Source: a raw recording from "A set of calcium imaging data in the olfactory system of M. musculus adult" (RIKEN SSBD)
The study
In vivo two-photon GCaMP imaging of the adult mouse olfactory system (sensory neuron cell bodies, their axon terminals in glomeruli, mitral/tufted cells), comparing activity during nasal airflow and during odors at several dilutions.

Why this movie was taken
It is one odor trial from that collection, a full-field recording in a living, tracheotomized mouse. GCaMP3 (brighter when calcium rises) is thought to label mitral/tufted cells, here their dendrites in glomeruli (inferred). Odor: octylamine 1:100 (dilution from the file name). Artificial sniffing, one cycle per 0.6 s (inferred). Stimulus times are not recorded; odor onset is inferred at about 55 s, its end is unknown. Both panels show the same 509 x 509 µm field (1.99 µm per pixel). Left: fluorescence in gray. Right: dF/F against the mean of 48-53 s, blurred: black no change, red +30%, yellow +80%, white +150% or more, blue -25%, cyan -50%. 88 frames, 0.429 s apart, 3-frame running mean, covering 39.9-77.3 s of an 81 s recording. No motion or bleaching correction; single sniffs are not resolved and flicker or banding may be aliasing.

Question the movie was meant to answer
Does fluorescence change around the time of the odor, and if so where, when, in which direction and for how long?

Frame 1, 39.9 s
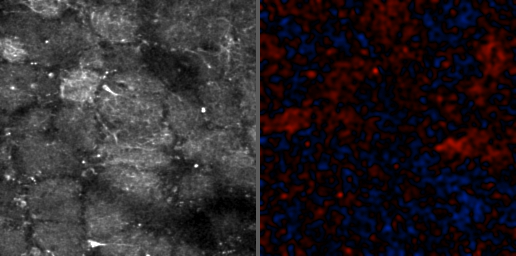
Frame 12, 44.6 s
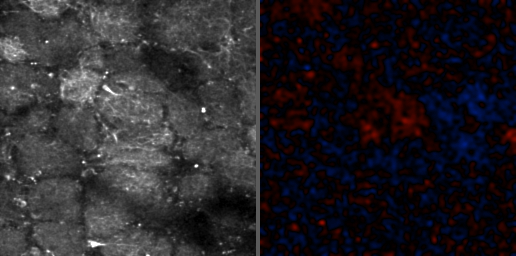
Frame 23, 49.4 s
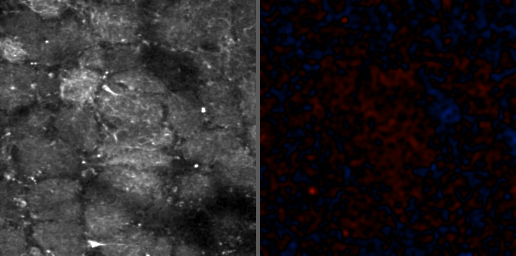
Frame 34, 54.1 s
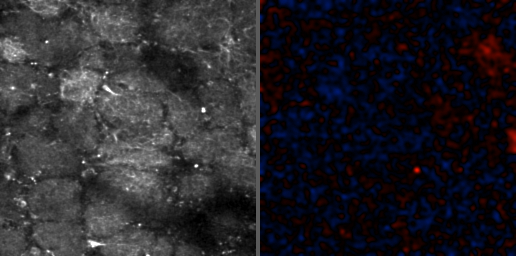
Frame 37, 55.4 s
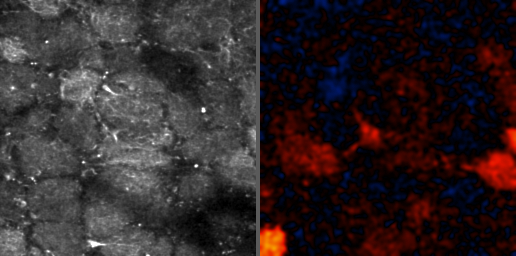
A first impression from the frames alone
The glomeruli brightest at rest appear to be those octylamine lowers most, while dim ones are excited. Seen: before odor the brightest textured neuropil lies left of centre, at the left edge and at the top edge. These are among the most deeply lowered sites after 56-57 s, and the one left of centre visibly dims in the raw panel. Strong excitation appears in tissue that was dim at rest. Known: airflow alone activates many glomeruli, and GCaMP reports only a fall from existing calcium. Inference: bright glomeruli may be tonically airflow-driven and lose that drive during odor, so a map of suppression could partly be a map of airflow drive. Low F0 inflates rises, but high F0 would shrink percentage falls, so the denominator alone does not explain deep falls in bright sites. A floor effect and expression differences remain possible.

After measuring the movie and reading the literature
Odor quiets glomeruli already following each sniff
In one mouse's smell center, all six of the units that glowed brightest at rest were dimmed by the odor octylamine, and in all nine dimmed units a ripple that looks like the sniff rhythm also shrank, while most of the dimmest units barely changed.

The tests that would settle the cause could not be run: no airflow-off movie, sniff record, second odor, expression marker or other animal was available. What follows is one field in one mouse, seen in three trials of one odor.

In these recordings mitral/tufted dendrites fill glomeruli, each thought to serve one odorant receptor. The first reader saw that the glomeruli brightest at rest were those octylamine dimmed, and suggested airflow was already driving them. The dimming holds: 6 of 6 brightest regions among 31 ended up suppressed, and the three named ones lost 29-46% of their fluorescence in every trial. It appears in raw fluorescence and with resting brightness taken from other trials; motion and saturation are negligible. The claim that dim ones are excited fails: of the 10 dimmest, 8 did nothing and 1 rose.

An indirect test of the airflow idea is possible. A sniff every 0.6 s, sampled every 0.429 s, should masquerade as a 0.664 Hz ripple. Such a ripple is present before odor in particular glomeruli. During odor it shrank in 9 of 9 suppressed regions, below half in 7, always more than brightness fell, and grew in 10 of 10 excited ones. Among 21 regions not excited, it predicted the depth of the fall (rho -0.80; -0.66 at fixed brightness), and tiles without drawn outlines agreed (-0.68, partial -0.56). Most other frequencies predicted poorly.

Several results limit this. The ripple does not set the response sign: of 15 regions with a strong one, 8 were suppressed and 6 excited. Region 16 had the strongest and fell only 13%. Slow 0.2 Hz fluctuation also predicted falls (-0.58), the ripple also fell in 8 of 12 non-responders, and within the 9 suppressed regions alone the correlation is not significant (p 0.24). Brightness keeps separate predictive value, probably expression or a floor. Row-by-row phase favours a truly fast rhythm in 11 of 14 regions, short of significance (p 0.057).

Seen, then, is loss of an apparent sniff-locked ripple where fluorescence falls. Untested is whether airflow or odor traces drive it, and whether the loss starts in the nose or the bulb.

The nearest paper opened, PMC13116878, shows an uneven resting map, partly airflow-driven, and says it permits graded decreases. Inhibited juxtaglomerular cells are known to be active beforehand (PMC3578271), and mitral/tufted suppression accompanies lost glutamate drive (PMC8059884). What remains new is the glomerulus-by-glomerulus link between ripple and depth of fall. The likely source (Iwata et al. 2017) and Economo et al. 2016 could not be read.

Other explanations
1. Floor effect: similar inhibition everywhere, visible only where there is activity to lose. Not excluded and compatible with the favoured account; about 60% likely to be part of it. Test missing: a baseline-independent readout of inhibition.

2. Expression or focus sets F0. Against as sole cause: percent falls deepen with F0, and the ripple predicts falls at fixed F0. For: F0 keeps an independent partial correlation of -0.59 (ROIs) or -0.29 (tiles), and ROIs 1 and 2 remain bright while suppressed. About 15% as main cause; very likely a contributor. Test missing: calcium-independent marker.

3. General activity level rather than sniff-locking. For: the 0.2 Hz band also predicts falls (-0.58). Against: 0.3-0.5 and 0.85-1.05 Hz predict weakly. About 25%.

4. Ripple is a true slow oscillation, motion or lamp flicker. Against: sits at the predicted alias, absent from the dark vessel region and many dim ROIs, confined to glomeruli, changes oppositely in suppressed (9/9 down) and excited (10/10 up). For: row-phase test falls short of significance (p 0.057), and tiny bright debris spots show some power in this band. About 15%.

5. Ratio, offset or background artefact: raw dF, cross-trial F0 and offset subtraction argue against. About 5%.

6. Receptor-level inhibition, lateral inhibition or presynaptic inhibition as the source: untested.

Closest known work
Nearest opened: PMC13116878 (Fink et al. 2026). Same: glomerulus-specific resting activity, partly airflow-driven, and a statement that this basal map permits graded decreases to odor. Differs: ratiometric Twitch-2B, awake freely breathing mice, pan-neuronal label; in the passages read, no glomerulus-by-glomerulus link between basal level or sniff-locking and depth of suppression. That link, in one field with one odor, is what is left as new.

PMC3578271 (Homma et al. 2013; opened). Same: inhibited glomeruli; 7 of 7 inhibited juxtaglomerular cells tested were continuously active. Differs: juxtaglomerular cells; no resting-fluorescence or sniff map.

PMC8059884 (2021; opened). Same: suppressed M/T calcium nearly always goes with suppressed glutamate signal. Differs: not tied to resting brightness in passages read.

PMC6597857 (Short & Wachowiak 2019; opened). Same: visibility of suppression with GCaMP6f depends on baseline activity. Differs: 0.25 Hz inhalation, few clean-air responses.

PMC11908152 (2025; opened). Same: suppressed M/T glomeruli. Differs: concentration series, no resting-F analysis in passages read.

PMC7335155 (2020; opened). Antagonism in sensory neurons; inhibitory responses easier to detect in glomeruli than in somata.

PMC6474342 (Economo et al. 2016): not openable.

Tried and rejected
- 'Dim glomeruli are excited': rejected, 1 of 10 dimmest excited.
- Brightness predicting response sign: weak, not significant without the three brightest.
- Ripple predicting sign: not supported, 8 suppressed and 6 excited among 15 strong ones; rho -0.31, p 0.08.
- Ripple predicting depth within the 9 suppressed alone: p 0.24.
- Row-phase slope as proof of a fast rhythm: suggestive only, 11 of 14, p 0.057.
- Sniff band as the only predictive band: rejected, 0.2 Hz also predicts.
- Denominator, offset, motion, saturation, duplicate frames: rejected.
- Hand-drawn outlines as the source of the result: tiles reproduce it. ROIs were drawn after I had seen the response map.

Could processing produce it? The 3-frame mean cuts 0.664 Hz to about 0.18, and I correct by dividing, which amplifies noise about 5.5-fold; the same filter applies to every region, so it cannot create glomerulus-specific or opposite-signed changes. Fixed 8-bit display contrast and gamma limit absolute F. Only 39.9-77.3 s is included, so earlier baseline is unseen. P values assume independent regions; neighbouring ROIs or tiles may share glomeruli, and the non-excited subset is selected on response.

